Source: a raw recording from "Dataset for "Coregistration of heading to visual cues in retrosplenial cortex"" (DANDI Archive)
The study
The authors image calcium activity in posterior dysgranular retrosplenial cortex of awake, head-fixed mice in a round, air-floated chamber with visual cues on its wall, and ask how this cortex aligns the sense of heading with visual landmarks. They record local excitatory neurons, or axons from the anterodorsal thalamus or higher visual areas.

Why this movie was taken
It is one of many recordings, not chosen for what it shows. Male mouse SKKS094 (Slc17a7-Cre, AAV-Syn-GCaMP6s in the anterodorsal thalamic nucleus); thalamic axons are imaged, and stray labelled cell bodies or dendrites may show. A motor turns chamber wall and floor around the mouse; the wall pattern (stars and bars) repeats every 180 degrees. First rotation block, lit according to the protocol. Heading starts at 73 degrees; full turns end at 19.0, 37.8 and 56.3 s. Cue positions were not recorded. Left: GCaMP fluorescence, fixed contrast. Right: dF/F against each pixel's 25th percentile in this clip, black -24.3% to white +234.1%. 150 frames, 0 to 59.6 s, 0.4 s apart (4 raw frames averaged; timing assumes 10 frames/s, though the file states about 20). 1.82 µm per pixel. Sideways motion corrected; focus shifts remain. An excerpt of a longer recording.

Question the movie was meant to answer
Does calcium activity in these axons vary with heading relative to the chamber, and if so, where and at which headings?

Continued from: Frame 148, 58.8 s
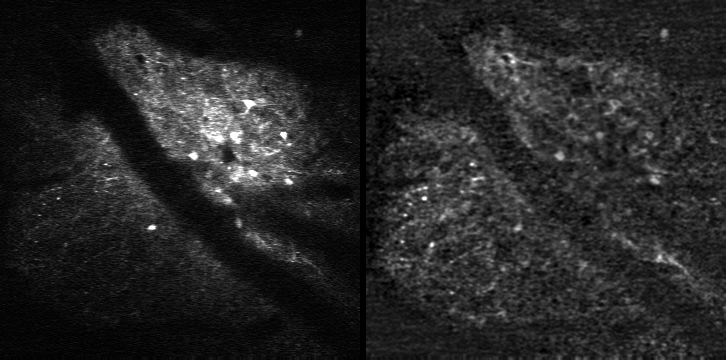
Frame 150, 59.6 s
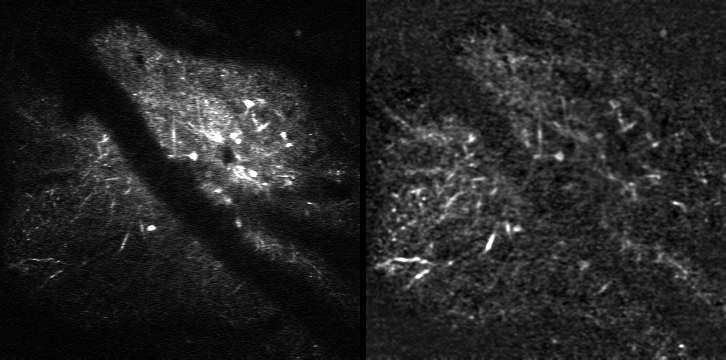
Neurites across the vessel probably fire as the clip ends, in a slice that is nearly steady. Several thin branching fibres and a short, thicker segment beside the compact body appear by 59.2 s and double in brightness by 59.6 s, when a tuft beside the vessel and short segments inside the wedge also stand out. The compact body, vessel border and wedge tip barely change, so calcium entry is the better explanation, though slow drift cannot be excluded. The bead-like spots of 58.8 s dim over the same time, as they would if their own burst had ended. The neuropil across the vessel stays raised, brighter than at earlier times with a similar slice, which leaves room for activity in many fine thalamic axons.

This is about 55 to 65 degrees into the fourth turn. Earlier turns showed different neurites at this heading. Many neurites probably carried calcium transients in this clip, and some fired more than once at widely separated headings, but irregular depth changes and uncertain identity leave heading tuning in thalamic axons neither shown nor excluded.

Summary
In other work, anterodorsal thalamic neurons fire around preferred headings and deliver that signal to retrosplenial cortex, where landmarks can help align it. GCaMP6s reports the resulting calcium, smeared over a second or more. Here, labelled neuropil fills a wedge beside a probable vessel throughout about 3.2 turns, crossed by thin, beaded possible axons and thicker processes, probably dendrites of stray neurons.

The cortex moved along the optical axis every few seconds (including 2.8, 6.4, 11.2, 17.2, 25.6, 31.2, 36.8, 44.4, 48.4, 52.8 and 57.2 s), exchanging sets of neurites.

Between these shifts, selected neurites rose within about a second and faded over one to several, while nearby anatomy largely held, as spiking would produce. The strongest case is a whole dendritic tree that lit at 18.8 to 19.6 s and decayed over the next four seconds, followed by a tuft and a branched node at 20.4 to 21.6 s. Widespread transients like these are known from apical tufts (PMC6974354). A steadier recording of the same field in this mouse also shows this tree lighting and fading without a focus shift. Other episodes came at 8.4 to 9.2, 14.4 to 14.8, 24.0 to 24.8, 28.8 to 30.0, 32.4 to 34.4, 40.8 to 42.8, 46.0 to 47.6, 54.4 to 55.2 and 59.2 to 59.6 s.

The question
This movie does not answer whether calcium in the thalamic axons varies with heading. Neurites were active, but the clearest ones look like stray dendrites, and none is proven to be a thalamic axon.

Neurites that could be recognised again did not keep to one heading, measured from the start of each turn. A forked upper-wedge neurite fired near 170 and 280 degrees in turn one and 105 degrees in turn two. A slender fibre across the vessel fired near 110 and 210 degrees in turn two. A neurite along the wedge's upper edge was bright near 205 and 285 degrees in turn two and 190 and 340 in turn three. The tree peaked near the starting heading after turn one but was dark at 39.6 s in a similar slice. None of these shows a single sharp preferred heading, but three turns with changing depth cannot establish or exclude tuning in the axons, or locate it.

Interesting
1. Whole arbors lit in succession, three within about three seconds (18.8 to 21.6 s). They could be neighbouring tufts sharing input, or one movement or arousal event driving many cells. I am confident of the activity, less so of the cells' identity. Volumetric imaging that traces each arbor to a soma or to a thalamic axon, with a calcium-independent label, would test this.

2. After nine of eleven focus excursions the wedge neuropil came back 10 to 25 percent brighter at nearly the same depth and usually faded within about two seconds. Movement or arousal may drive the labelled axons, or a small remaining depth offset may mimic this. The brightening is measured; its cause is uncertain. The excursions themselves did not repeat reliably from turn to turn. Filming the mouse and tracking depth with a second label would separate the explanations.

3. Labelled neuropil stayed denser in the wedge than across the vessel. Thalamic innervation could be patchy, or the wedge could lie in a different layer; in granular retrosplenial cortex these axons concentrate in the top of layer 1 and in layer 3 (PMC8233040). Vessel shadowing or uneven labelling could mimic this. The contrast is clear, its cause unknown. Histology registered to the imaging field, with thalamic terminals and cell bodies labelled, would test it.

